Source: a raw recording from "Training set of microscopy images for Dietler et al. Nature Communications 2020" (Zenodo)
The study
The authors gathered phase-contrast images of live budding yeast (Saccharomyces cerevisiae, W303 background) to train YeaZ, a network that segments yeast cells. The whole set includes normally growing, cell-cycle-arrested mutant and DNA-damaged cells, in synthetic complete medium with glucose, galactose or raffinose.

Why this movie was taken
It is one recording of many, collected as training material, not chosen for a particular event. Genotype, sugar, treatment and any stimulus times are not recorded, and there is no designated control. By the general methods, cells grew in a CellASIC microfluidic chip and were imaged at 60x. There is one greyscale phase-contrast channel and no fluorescent marker; bright rims around cells are phase halos. The single panel is 350 x 420 pixels, about 0.108 µm per pixel (inferred). The bright vertical band at the left is probably part of the culture chamber (inferred). There are 30 frames in stored order, inferred to be time order; frame interval, its evenness, and start and end times are unknown. The field is a crop of a larger image, so anything outside it is lost. Brightness was scaled with one fixed contrast; frames were not registered.
Question the movie can be used to answer: what, if anything, changes in the number, size, shape, position and appearance of the cells over the recording?

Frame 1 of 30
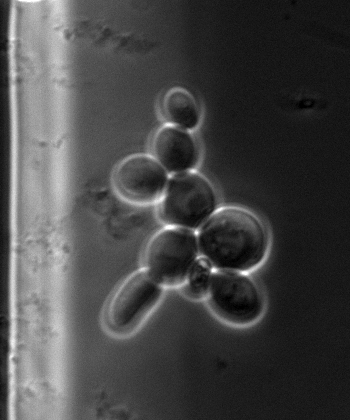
These are budding yeast, walled cells that multiply by growing a daughter from one site on the mother. In normal growth, actin cables carry secretory vesicles to that site. Early delivery to the tip lengthens the bud, then delivery spreads over its surface and rounds it. After the nucleus divides, a septum closes the neck and enzymes from the daughter loosen the wall, though relatives often stay touching. The recording can show whether these cells bud, enlarge, change shape or die, but strain, sugar and treatment are unrecorded.

The cluster holds nine bodies in contact, probably mostly one family. The largest cell, roughly 7 µm across, has a granular interior with rounded structures that are probably vacuole and organelles, and its neighbour in mid-chain shows a similar rounded compartment. The small cell at the chain's tip may be a bud or recent daughter, but no neck is resolved. One cell at the opposite end is a rod about twice as long as wide, which suggests prolonged tip growth, as in a delayed cell cycle, though a single frame cannot establish that. Wedged among the larger cells, a small, shrunken, coarsely granular body is probably a dying or dead cell. The others keep smooth outlines and dense cytoplasm, consistent with intact cells; whether they are growing is still unknown.

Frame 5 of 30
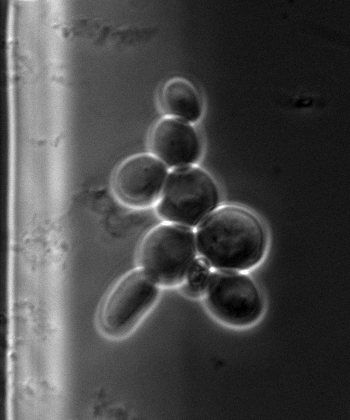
The intact cells are alive and enlarging, but none has visibly started a new bud, so the cluster still holds nine bodies. The second cell of the chain, the mid-chain cell, the round cell beside the rod and the small end cell all widen slightly and gradually, each gaining roughly 10 to 20% in outlined area. Turgor probably stretches their walls while secretion adds new wall and membrane around much of the surface. Because the neighbours remain in contact, this growth pushes the end cell outward, by more than the small drift of the field.

In the mid-chain cell, the internal compartment shifts from rounded to crescent-like and back, consistent with a vacuole changing shape or rotating, although focus could contribute. The rod is displaced outward and swells slightly, by about 0.3 to 0.4 µm in both length and width, while its free end stays blunt, so growth focused at the tip is not supported here. The wedged granular body does not grow, which strengthens the reading that it is dead or dying. Growth without budding could reflect G1, enlargement of existing buds or an arrest; this stretch is too short to tell.

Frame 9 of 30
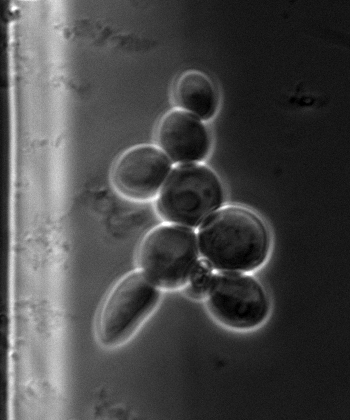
The rod may now be resuming polarized growth at its free end, which would weaken the earlier reading that tip growth was not under way. That end stays blunt for most of this stretch, then narrows and reaches farther out in the last frame while the base stays against its neighbour. Vesicle delivery focused on a small patch of wall could produce this taper, but a tilt of the cell could too, so the outgrowth must persist to be convincing.

The intact cells keep enlarging slowly without a visible new bud. The cell on the flank of the chain becomes more oval, and the two outer chain cells shift together, probably pushed aside by growth and contact below.

The mid-chain cell rearranges its organelles: its pale, probably vacuolar region goes from a broad patch to a crescent around a round, darker body. This could be a lobed vacuole folding around the nucleus, though an unlabelled image cannot identify either, and focus may add to the change.

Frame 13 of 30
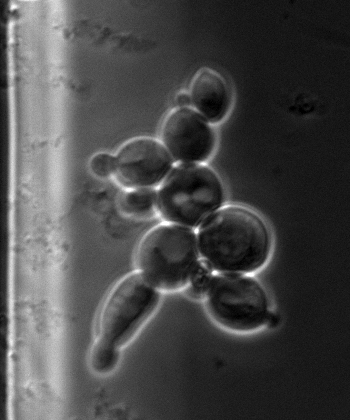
The cluster has switched from general enlargement to budding, and five buds emerge almost together. In each parent, G1 cyclin-CDK activity has probably polarized Cdc42, which directs actin and secretion to one patch inside a septin ring. The rod leads: its taper persists and becomes a rounded bud, so tilt no longer explains it. Its waist is shallow, only slightly narrower than the bud, so this may be renewed tip growth of one elongated cell and not a standard new bud. The flank cell comes to a point, then bulges into a clear bud. The mid-chain cell probably bears the one below it, and the cell beside the dead body and one of the two outer chain cells start smaller ones.

The earlier growth without budding therefore fits G1 better than a lasting arrest. Two other fields of this series also show their first new buds in these same few frames, which favours release from a shared delay over similar birth times; its cause is unrecorded. The largest cell and the round cell beside the rod show no bud, while the chain's end cell has become pointed.

The mid-chain cell's pale region, probably vacuole, stretches into a band, then forms two lobes; whether any enters the bud is unresolved.

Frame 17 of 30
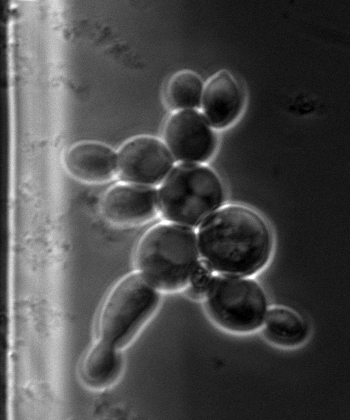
The five buds have become the cluster's main growth sites, while their mothers hold nearly constant size. Actin cables are probably steering most new membrane and wall material through each neck, leaving little for the mother's surface; the unbudded largest and end cells, in contrast, still widen slightly. Growth is steady but uneven: the flank cell's bud roughly doubles in length and becomes oval, as does the bud beyond the cell next to the dead body, consistent with sustained tip delivery. The outer-chain bud enlarges as a near-sphere, suggesting more even delivery. The rod's bud had led and still lengthens, but it widens only from about 3.3 to 4 µm and is overtaken in size, so it may be growing more slowly.

The spherical bud sits on the second chain cell, probably its mother, and crowds the end cell sideways. That end cell keeps its point without producing a bud, and the largest and round cells also remain unbudded. The mid-chain cell's probable vacuole rounds into larger lobes, with a fainter third one appearing last. No bud visibly separates, and each still meets its mother at a waist, broad in the rod and narrower in the others.

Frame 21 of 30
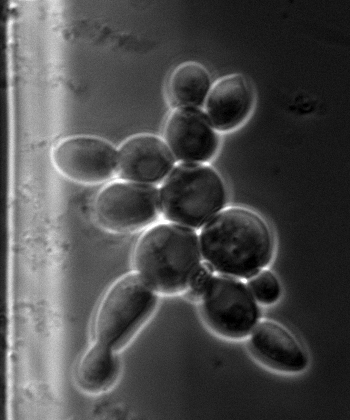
The largest cell has now entered the budding cycle, so its long unbudded phase was a delay and not a permanent arrest. A small bud emerges where it meets the cell beside the dead body, then swells within two frames to about 3 µm. The largest cell is the likely mother, because its neighbour still carries a bud and yeast normally start a new one only after dividing. Its size may supply vesicles quickly. The new bud wedges against that neighbour, which shifts away and swings its own bud outward.

That older bud and the flank cell's bud keep lengthening and now rival their mothers in length, consistent with sustained tip delivery. The rod's bud has slowed markedly, widening by only about 0.3 µm over this stretch, but it has not stopped.

In the mid-chain cell, the separate lobes give way to one large rounded compartment, probably by vacuole fusion, though focus may contribute. The round and pointed end cells remain unbudded, and no daughter visibly separates.

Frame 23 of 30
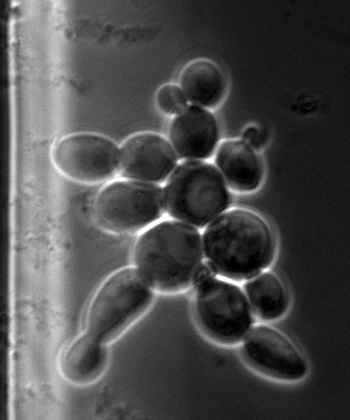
The outer chain is entering another round of budding, and the pointed end cell joins the cycle after a long delay. That cell rolls around the second chain cell, through more than a right angle in two frames, until it rests beside the mid-chain cell, probably because the growing spherical body pushes it and their contact has loosened. A small bud then appears, probably at a corner of its blunt base, close to where it had touched the second chain cell, and not at its point. The point may therefore mark an earlier polarity site that was abandoned, although the large rotation between frames leaves the exact bud site uncertain. A bud beside the birth end would fit the axial pattern of haploid a or α yeast (PMC10617600).

Another bud emerges in the crevice between the second chain cell and its spherical daughter, then reaches about 3 µm. The second chain cell is probably the parent: axial budding reuses the area beside the last division site, and mothers usually start before daughters. Either parentage implies that the previous pair has divided, despite remaining in contact.

The largest cell's bud expands quickly, opening a gap between the largest cell and the cell beside the dead body. The rod's bud widens slightly. The round cell keeps enlarging but remains unbudded.

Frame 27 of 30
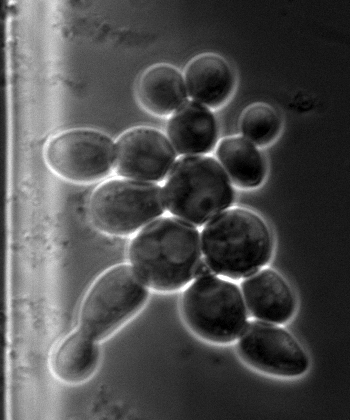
The three youngest buds are now the cluster's main growth sites, and no further bud starts. The second chain cell's newer daughter swells steadily from about 3 to 5 µm and matches its spherical sister, while the mother stays constant in size. Both daughters sit side by side at one pole, which supports this cell as the repeat mother and fits axial budding. The pointed end cell's bud nearly doubles in width and rounds up, so secretion has probably spread from the tip over its surface. The largest cell's bud widens more gradually and presses against the neighbouring oval daughter, while its mother has stopped enlarging.

The older oval daughters grow more slowly, by roughly 15 to 20% in outlined area, and the rod's bud barely changes. Their mothers have not rebudded but are widening again, most clearly the cell beside the dead body and the mid-chain cell. Since most growth during budding is confined to the bud and mothers expand mainly in G1 (PMC6303054), this hints that those pairs have divided; without a nuclear marker, it is unresolved.

The round cell remains unbudded, but its pale, probably vacuolar lobes become distinct. In the mid-chain cell, the large compartment loses its round outline and a dark body shifts position, perhaps a vacuolar inclusion or a cytoplasmic fold.

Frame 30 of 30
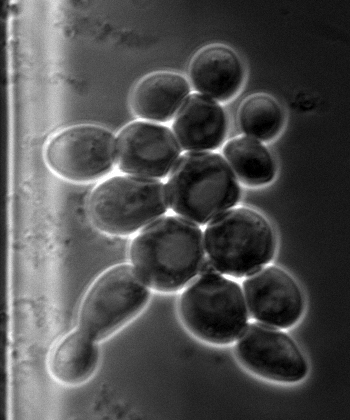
The cluster finishes still growing, with no new bud: the nine starting bodies have become seventeen through eight budding events, and the shrunken body stays inert. The younger daughters enlarge fastest. The buds of the largest and end cells each gain about 30% in outlined area, while the newest daughter of the second chain cell lengthens to about 6 µm and becomes oval. The oval daughters and the cell beside the dead body also gain, by under about 10%, so older pairs have slowed but not stopped. In the final step the newest chain daughter swings down against the flank cell, whose wall flattens, so the neck is probably flexible or already cut; separation is not resolved.

Vacuoles probably reorganize cell by cell. The round cell's lobes give way to one large compartment, consistent with fusion, and the mid-chain cell's becomes a smooth oval. Its dark body disappears within one frame, favouring a cytoplasmic fold or focus over a lasting inclusion. The second chain cell instead goes from one round compartment to several lobes, which argues against a shared osmotic response.

The round cell never buds; delay and arrest remain indistinguishable.

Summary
Budding yeast grow by directing secretion to a polarized wall patch, building a daughter through a narrow neck. The cluster began as nine contacting bodies, one shrunken, granular and probably dead. Through frame 9, the intact cells mainly enlarged without a clear bud, consistent with G1, although the rod tapered at its free end. By frame 13, five cells had buds. Most lengthened or rounded up by frame 17 while their mothers stopped widening; the rod's bud soon slowed. The largest cell budded at frame 19. By frame 23, the pointed end cell had budded, probably away from its point, and the second chain cell had probably started a second daughter. Those three young buds dominated growth through frame 30, while older daughters grew more slowly and some of their mothers widened again. Expanding cells pushed and rotated neighbours and flattened shared walls, while probable vacuoles reorganized differently in each cell. The cluster ended with seventeen bodies: growth and budding continued, but the cells were not synchronized throughout. The frame interval is unknown, so rates cannot be given.

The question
The movie answers clearly for visible changes and only partly for causes. Bodies increase from nine to seventeen through eight budding events, first visible at frames 10 to 13 (five), 19 (one) and 22 to 23 (two); some mother assignments are inferred. Buds enlarge most between frames 13 and 30. The round cell widens through most of the movie, while the mid-chain cell and the cell beside the dead body widen, pause while their buds grow, then widen again. The rod tapers (frame 9), buds (frames 10 to 13) and becomes pear-shaped (frame 30). The end cell becomes pointed (frames 11 to 13) and rolls beside the mid-chain cell (frames 21 to 23). Internal compartments change repeatedly. The dead body never grows and is less exposed by frame 30, probably compressed or covered. Completed divisions, genotype and treatment effects remain unresolved.

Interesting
1. The round cell widens from about 5.5 to 7.5 µm without an assigned bud. Growth may be uncoupled from cell-cycle entry. The enlargement is clear; arrest is uncertain, because the bud touching it was assigned to the mid-chain cell and the rod could be its own attached bud. Whi5 and septin reporters with a nuclear marker, in a longer recording, would test this.

2. The rod's base widens from about 4 to 5.7 µm between its halos while its bud slows early and the waist never narrows. Either secretion lost its bias toward the bud, or the rod is one elongated bud that paused and then resumed tip growth. In a sister field, a small bud already present at the start elongates from about frame 9 and gains a similar waist, which fits the second reading. The shape change is clear; the mechanism is speculative. Imaging Cdc42 activity, actin, septins and the nucleus, with pulse-labelled wall, would test it.

3. Five buds emerge between frames 10 and 13 after a shared lag, while other cells start later. Two sister fields also first bud between about frames 11 and 13, so if the recordings share a clock, a common cause such as adaptation to loading, a medium change or release from an arrest is more likely than similar birth times in one family. The clustering is clear; which cause is not. Tracking many clusters with known interval and treatment, with and without pre-adaptation, would separate these.

